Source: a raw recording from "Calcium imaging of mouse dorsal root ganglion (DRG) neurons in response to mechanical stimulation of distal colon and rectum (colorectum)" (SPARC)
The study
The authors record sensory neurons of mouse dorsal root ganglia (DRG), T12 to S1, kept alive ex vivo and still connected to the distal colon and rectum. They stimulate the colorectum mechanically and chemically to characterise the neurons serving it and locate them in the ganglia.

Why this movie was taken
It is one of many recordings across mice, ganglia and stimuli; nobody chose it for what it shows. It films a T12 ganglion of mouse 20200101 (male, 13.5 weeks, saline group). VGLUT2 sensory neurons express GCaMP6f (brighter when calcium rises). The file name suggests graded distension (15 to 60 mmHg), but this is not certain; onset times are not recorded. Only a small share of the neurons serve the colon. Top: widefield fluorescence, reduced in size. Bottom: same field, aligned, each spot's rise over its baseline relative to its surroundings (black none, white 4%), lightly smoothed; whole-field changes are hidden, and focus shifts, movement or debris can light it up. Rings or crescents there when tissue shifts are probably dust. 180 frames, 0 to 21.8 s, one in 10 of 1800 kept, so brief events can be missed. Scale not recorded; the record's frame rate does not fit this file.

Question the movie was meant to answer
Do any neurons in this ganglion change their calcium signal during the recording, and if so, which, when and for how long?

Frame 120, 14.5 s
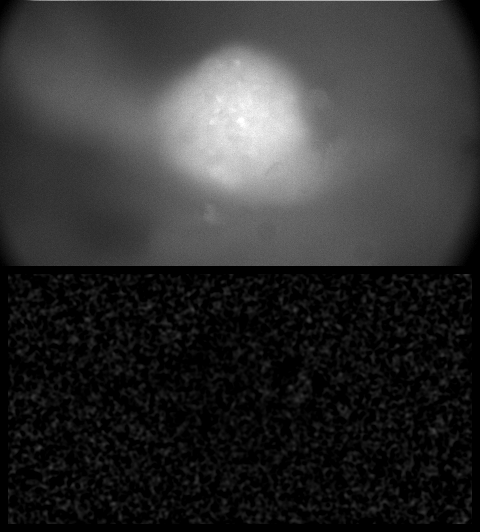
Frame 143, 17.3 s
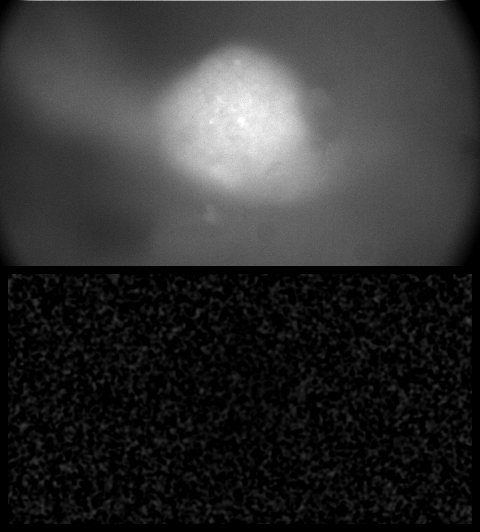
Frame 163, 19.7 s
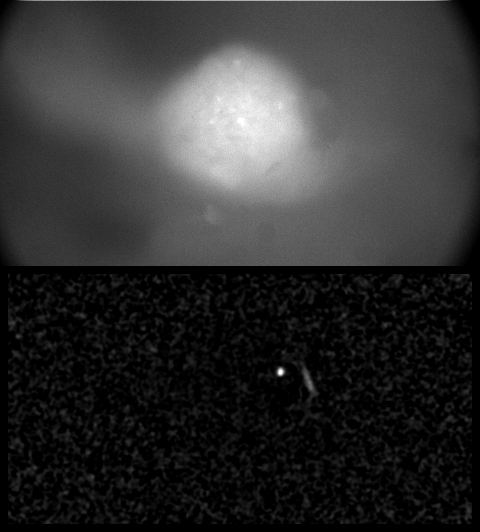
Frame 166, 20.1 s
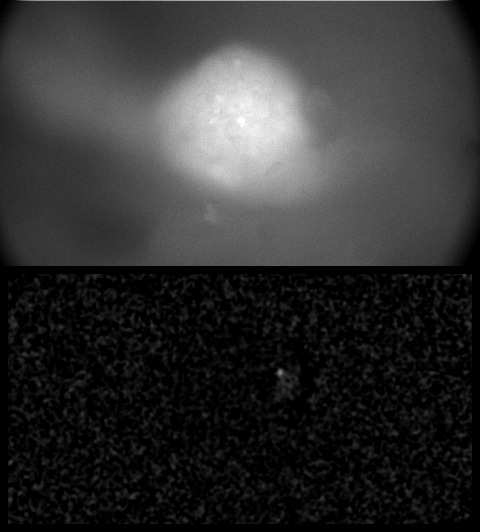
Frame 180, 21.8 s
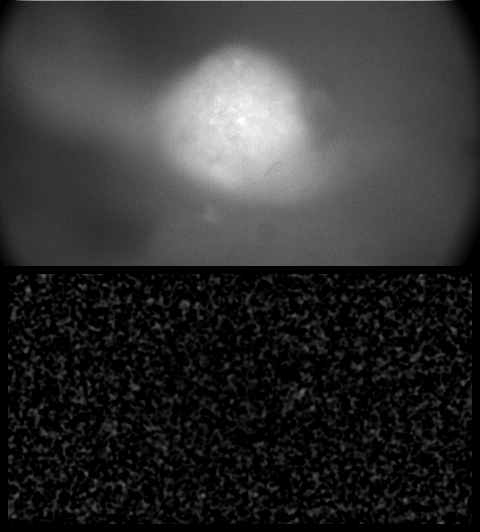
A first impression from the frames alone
A single VGLUT2 neuron produces the only convincing soma-sized calcium rise, and only in the last round of tissue movement. Frames: a compact spot absent at 18.9 s rises by about 3% at 19.2 s and 5% at 19.6 to 19.9 s, peaks again at 20.5 s and is lost by 21.2 s, always in one place. The same spot stays dark at matching stages of the earlier rounds. Established: GCaMP6f reports calcium that enters with spikes, and colon afferents are sparse in T12. Inference: if the rounds are rising pressure steps, the cell fires only at the strongest and could be a high-threshold colorectal afferent. Spontaneous firing, or excitation by the tug on the nerve itself, is also possible, and one firing episode cannot separate these.

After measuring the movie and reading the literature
One sensory neuron brightened only in last round
One nerve cell body in a mouse spinal sensory ganglion brightened briefly, as if firing a few impulses, only in the last round of what is probably stepwise inflation of the colon, and a different cell in a second recording of the same ganglion did the same at about the same moment of its own last round.

One soma in this T12 ganglion shows one convincing calcium episode, in 1 of 4 recordings examined. What made it fire is untested: there is no pressure record, no repeat distension at this focal plane, and no control for pulling on the nerve.

The event is in the raw pixels. Against its surround the spot is flat for 157 frames, rises to 3% at frame 159 and 5% at 162-164, dips to 1%, returns to 5% at 169 and is gone by 175, at a fixed place. No earlier frame exceeds 3 sd. It is present without registration, so alignment, the rise panel and its smoothing did not make it. Reduction in size could only dilute it. Keeping one frame in ten leaves spike number unknown and could hide brief events elsewhere. Refocusing is unlikely: with the spot masked, ganglion sharpness varies no more than at other times, though it is mildly raised at the second peak.

The tissue gives a rough clock. Flank movement recurs every 54 frames. In the two earlier matched windows the cell averaged 0.0 and -0.1%, against 3.5% in the last. Protocol recordings from two other mice show four ascending displacement plateaus, but with a shorter period, so equating round four with 60 mmHg is inference. Movement here does not grow from round three to four, which does not help the ladder reading.

A second cell supports stimulus locking. In the other distension recording of the ganglion, at another plane, a different soma rises to 4% only in its last round. Movement in the earlier rounds alone aligns the files at a 6-frame offset; the cells' onsets differ by 8. Random onsets would match that well about 3% of the time, a comparison made after the fact. One of that movie's earlier rounds is barely detectable, and both calcium rises precede the sharpest flank jerk. In the one shear recording at the first cell's plane it stayed silent.

A high-threshold colorectal afferent is the leading reading, about 60%. Spontaneous firing, traction on the nerve and build-up over repeated steps remain open. The claim covers two cells of one mouse, one episode each.

This would be an ordinary member of a known class. The laboratory's own paper defines high-threshold thoracolumbar colorectal neurons that answer distension and not shear; its lumbosacral study and a review describe the same profile. What is left is whether some cells wait for the last step alone, which this movie suggests but cannot establish.

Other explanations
Spontaneous firing: about 18%. For: one episode per cell, no unstimulated recording. Against: two cells in two recordings share the phase of their last rounds; no Z>8 event elsewhere in four movies.
Excitation by a tug on nerve or ganglion, or non-colonic tissue pulled at high pressure: about 17%. For: movement accompanies every round. Against: similar flank movement in round 3 (peak 1.10 against 1.06) and prolonged movement in shear evoked nothing; the rise precedes the sharp deflection. A nerve-stretch threshold crossed only in the last step is not excluded.
Build-up over repeated steps rather than absolute pressure: not separable, since the order is probably always ascending; contained in the main figure.
Movement, focus, debris or processing artefact: about 5%. Against: fixed place, flat ring, present in unregistered raw pixels. With the spot masked, ganglion sharpness in 157-176 stays within -1.7 to 2.7 sd, no larger than elsewhere (-2.6 to 3.0). For: sharpness is 2.0 sd at frame 169, the second peak, and correlates 0.40 with the cell over those 20 frames. The bright central soma stays flat (at most 0.6%), but 71% of its pixels are saturated, so it is a poor focus control.

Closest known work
Nearest: PMC7991386 (opened): same laboratory, preparation, reporter, stimuli and T12 ganglion; thoracolumbar high-threshold distension-only neurons are an explicit class. Differs: class defined by 30-60 mmHg, not the last step alone; this cell not named. Left as new: only one more example, with a possible last-step-only threshold that is not established here.
PMC6513768 (opened): same method in L5-S1; high-threshold class 18.2% in L6 and 45.5% in S1; one spike gives more than 3% and recovers in 1-2 s; colorectal afferents fire only a few spikes near threshold. Differs: lumbosacral.
PMC6288476 (opened): review; splanchnic high-threshold serosal/mesenteric afferents respond to noxious distension or stretch (serosal/vascular class: above 40 mmHg) and not to stroking. Differs: mainly nerve recordings.
PMC11017743 (not opened, abstract only): spontaneous calcium transients in L4 ganglion neurons in inflammatory pain; a lead for the spontaneous rival.

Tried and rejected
1. Ganglion registration as a stimulus clock: shifts of at most 0.3 px, too small; flank movement used instead.
2. Brightening of the top image row: same shape in all four recordings whatever the stimulus, so a recording artefact.
3. Soma scan in the two other ganglia found nothing, not even spots visible in their panels, so that null is not counted. Panel spots there mostly follow displacement, several at the same coordinates in both movies, suggesting dust.
4. Main and the other distension movie as simultaneous planes: rejected, round times differ by 6-8 frames. Their mean images correlate 0.86, indicating another plane.
5. Ganglion sharpness including the spot peaked at frame 168; masking the spot removed most of it.
6. My earlier statement that scans found nothing outside last rounds was too strong: main has a second Z 6.0 candidate at frame 48 (0.5%, 2 frames), at noise level because dips reach Z>6 too.
7. Clock: the second transient's width, 7-8 kept frames at 25% of peak, is 0.9 s on the stated clock and about 1.5 s at the paper's 50 frames/s. Not resolved, so times stay in kept frames.

